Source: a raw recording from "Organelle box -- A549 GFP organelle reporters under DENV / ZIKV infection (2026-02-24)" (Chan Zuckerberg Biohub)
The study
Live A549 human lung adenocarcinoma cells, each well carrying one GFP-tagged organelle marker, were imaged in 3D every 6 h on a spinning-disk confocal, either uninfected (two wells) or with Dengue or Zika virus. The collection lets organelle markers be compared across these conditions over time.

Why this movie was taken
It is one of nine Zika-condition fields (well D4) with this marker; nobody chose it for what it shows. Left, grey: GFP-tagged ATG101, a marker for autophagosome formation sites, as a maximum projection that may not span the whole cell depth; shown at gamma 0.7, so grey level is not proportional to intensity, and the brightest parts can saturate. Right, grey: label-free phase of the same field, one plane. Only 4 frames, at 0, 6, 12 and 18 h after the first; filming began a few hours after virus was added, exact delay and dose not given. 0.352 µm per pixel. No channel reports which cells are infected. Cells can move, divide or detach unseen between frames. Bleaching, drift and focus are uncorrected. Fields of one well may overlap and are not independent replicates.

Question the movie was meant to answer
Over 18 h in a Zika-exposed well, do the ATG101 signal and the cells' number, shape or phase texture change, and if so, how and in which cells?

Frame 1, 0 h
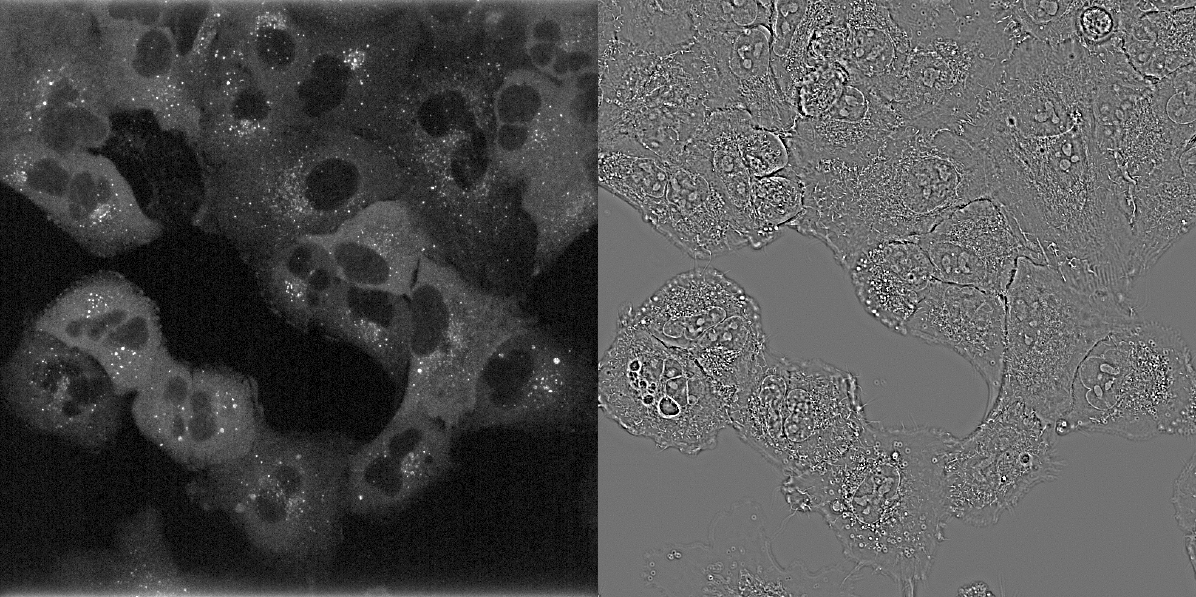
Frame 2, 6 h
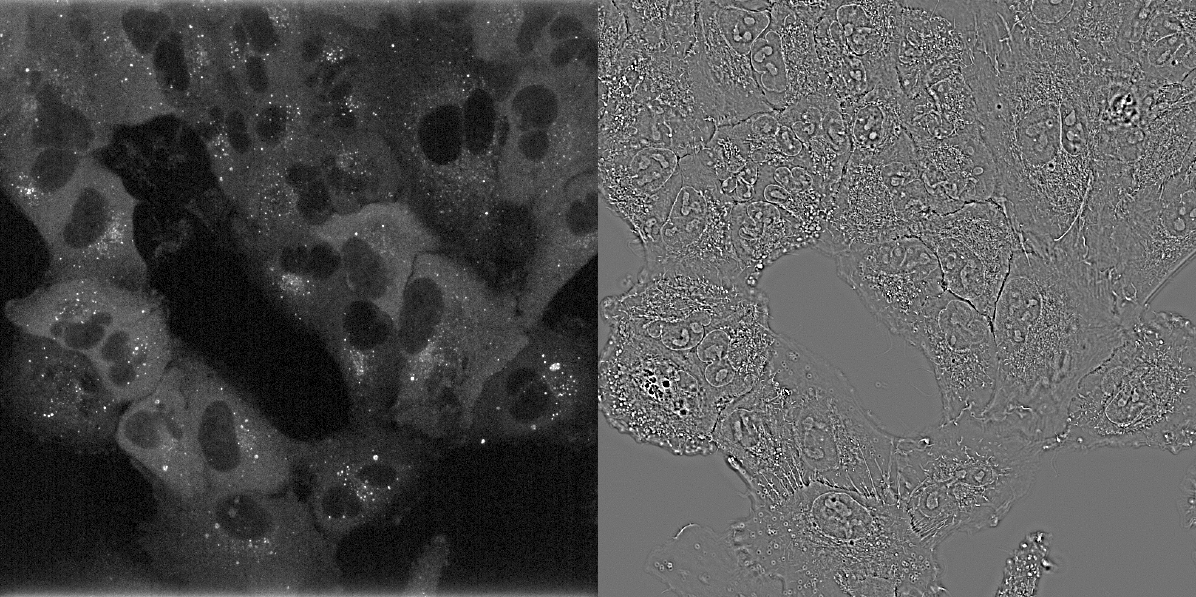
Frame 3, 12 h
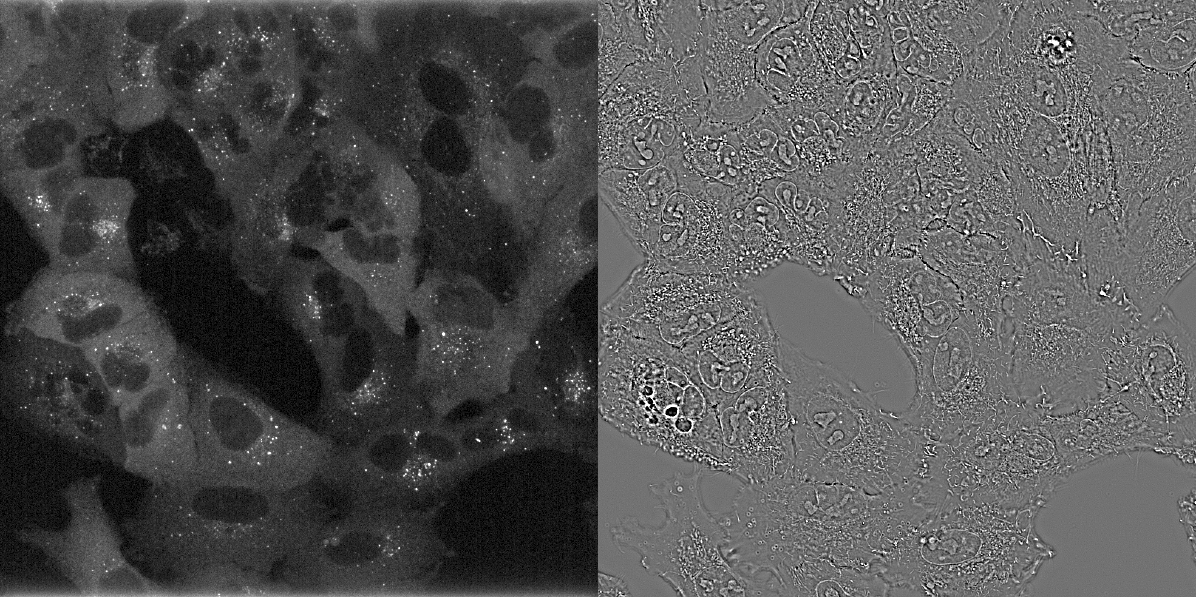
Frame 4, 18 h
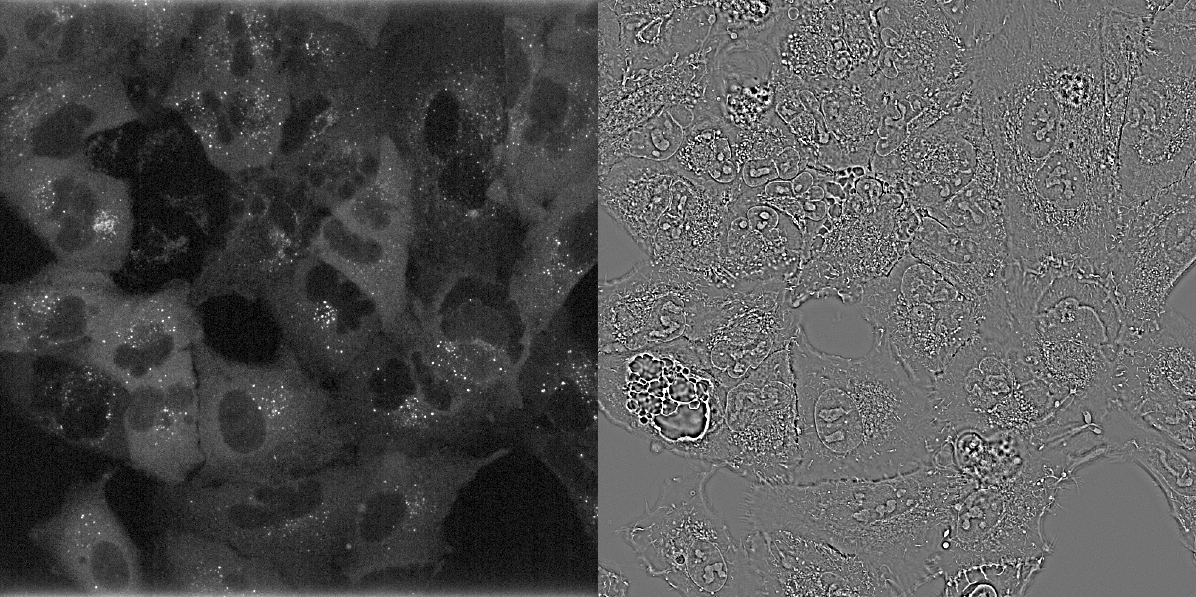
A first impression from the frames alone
One attached cell vacuolates in two phases: a fluctuating plateau, then a burst between 12 and 18 h, without added ATG101 puncta. Seen: vacuoles are present at 0 h, look smaller at 6 h, are large again at 12 h, and fill most of the cell at 18 h with one dominant compartment. ATG101 is excluded from the lumens, cytosol is pushed to a rim, and puncta line the mass without an obvious increase. The cell has not rounded or detached. Known: Zika can drive ER-derived vacuolation and paraptosis-like death. Inference: many small compartments beside one very large one suggest fusion or osmotic swelling past a threshold rather than steady growth. Autophagy initiation appears uncoupled from this severe organelle stress, either because ULK1 complex is not recruited or because turnover matches recruitment. Vacuoles already present at 0 h also allow a cause unrelated to virus, such as endosomal (PIKfyve-type) swelling.

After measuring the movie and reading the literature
One cell's vacuoles balloon within six hours
In a dish given Zika virus, one flat, attached lung cell kept a few small bubbles inside it for 12 hours and then filled about two thirds of its outlined area with them within six hours, while the spots marking the start of autophagy did not become more numerous and sat mainly along the thin walls between the bubbles.

What cannot be tested comes first: this movie has no infection stain, no membrane marker, no autophagy-flux assay and no frame between 12 and 18 h. The claim is therefore about one cell, followed through four frames, in one Zika-exposed well.

Seen: at 0 h this spread cell already had a cluster of vacuoles beside a lobed or multiple nucleus; at 18 h it was packed with them. Hand-outlined area was 83, 48, 81 and 694 µm², or 8, 4, 6.5 and 63 % of the cell, and the largest compartment reached about 13 µm. A core detector ranks the frames alike. Phase is one plane and GFP a maximum projection that may not span the cell, so areas are not volumes. A focus change could have made the 6 h dip, but not the final jump, because matching GFP voids appear at 18 h. 'Two phases' and a 'threshold' are not shown; steady exponential growth sampled every 6 h would look similar.

ATG101 puncta did not increase: 45, 52, 49, 36, or 31, 30, 28, 16 at a stricter threshold. Synthetic spots show that moderate and bright puncta were still detectable at 18 h, the faintest somewhat less so. Against a fall specific to this cell, a neighbour region fell too. Against 'no added puncta', density outside the vacuole envelope rose at one threshold, though that denominator omits septa. Projection also stacks puncta above and below vacuoles onto the mass. At 18 h puncta lay on walls, 1.05 px away on average against 2.49 at random and 1.50 when positions were matched for diffuse GFP. So most of this is because only septa and rim hold cytosol; a small residual is unresolved. Uncoupling of initiation from stress is untested.

The extreme form occurred in 0 of 5 other movies. A smaller similar cell occurred in 1 of 2 other Zika fields, 0 of 1 Dengue and 0 of 2 uninfected. That is too few for a virus link, and vacuoles present at 0 h speak against one. I put Zika-associated vacuolation at 45 %, virus-independent endosomal swelling at 38 %, terminal swelling at 14 % and mistaken identity at 3 %.

The dataset has no paper. The nearest account that I opened is a review (PMC6971992) of Zika-induced ER-derived vacuolation and paraptosis-like death; the primary 2017 paper could not be opened. Infected myoblasts and neural progenitors also vacuolate. I found no ATG101 report for such cells in the searches made, so what is left as new is a null count in one cell. Membrane markers, an infection stain and frames every few minutes would decide it.

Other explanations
1. Endosomal, lysosomal or macropinosome swelling unrelated to virus (PIKfyve-type or methuosis-like); about 38 %. For: round lucent vacuoles of very unequal size, juxtanuclear already at 0 h; A549 can vacuolate by methuosis (abstract). Against: none in 2 uninfected fields, but so rare an event makes that absence weak.
2. Terminal osmotic swelling of a dying cell; about 14 %. For: nucleus not visible at 18 h; dying cells seen in virus fields. Against: flat, attached, GFP retained in the rim.
3. Different cell or overlying dead cell at 18 h; about 3 %. Against: position, neighbours, dim GFP.
Separate questions: focus cannot explain the 12-18 h jump (GFP voids agree) but may explain the 6 h dip (about 50 %). Fusion, osmotic swelling and steady exponential growth cannot be separated at 6 h spacing; a 'threshold' or 'two phases' is not shown.

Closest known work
Nearest opened: PMC6971992 (passages), a review summarising time-lapse and electron microscopy of extensive ER-derived vacuoles and paraptosis-like death in Zika-infected cells, blocked by PI3K/Akt inhibition. Same: vacuole-filled cells in Zika culture. Different: infection and membrane identity established there; no ATG101 in the passages read. Left as new: only an ATG101 puncta count and location in one such-looking cell.
Its primary source, Monel et al. 2017 EMBO J, PMC5470047: tried, not in the open collection; known only through citations, which name HeLa cells, fibroblasts and astrocytes.
PMC9555206 (opened, passages): vacuoles in Zika-infected neural progenitors by EM, seen at 9-16 h, more at 72 h.
PMC7508361 (opened, passages): paraptosis-like vacuolation in infected myoblasts, 48 h.
PMC12713146 (opened, passages): live profiling of autophagy puncta in Zika infection; the words A549, vacuol and ATG101 returned no matching passage; close in method only.
PMC9267113 (abstract only): methuosis vacuoles in A549, a virus-free route.
PMC11581322 (abstract only): BK polyomavirus early-wave vacuolation from 3 h, another virus.

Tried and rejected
Rim-fill segmentation found almost none of the vacuoles visible to the eye. Local phase contrast marked edges and crowding, not vacuoles. A first measurement stopped on a panel-width error and was rerun with 598 px panels. The dark-core detector found the known case but mostly hit dying cells elsewhere, so it only chose crops. Doubled punctum density at 18 h was not accepted: it depends on threshold and leaves out septa. My earlier statement that exclusion fully explains wall location was narrowed after the GFP-matched test left a small residual. A cell-specific fall in puncta was rejected because the neighbour fell too. All 5 allowed other movies were used.

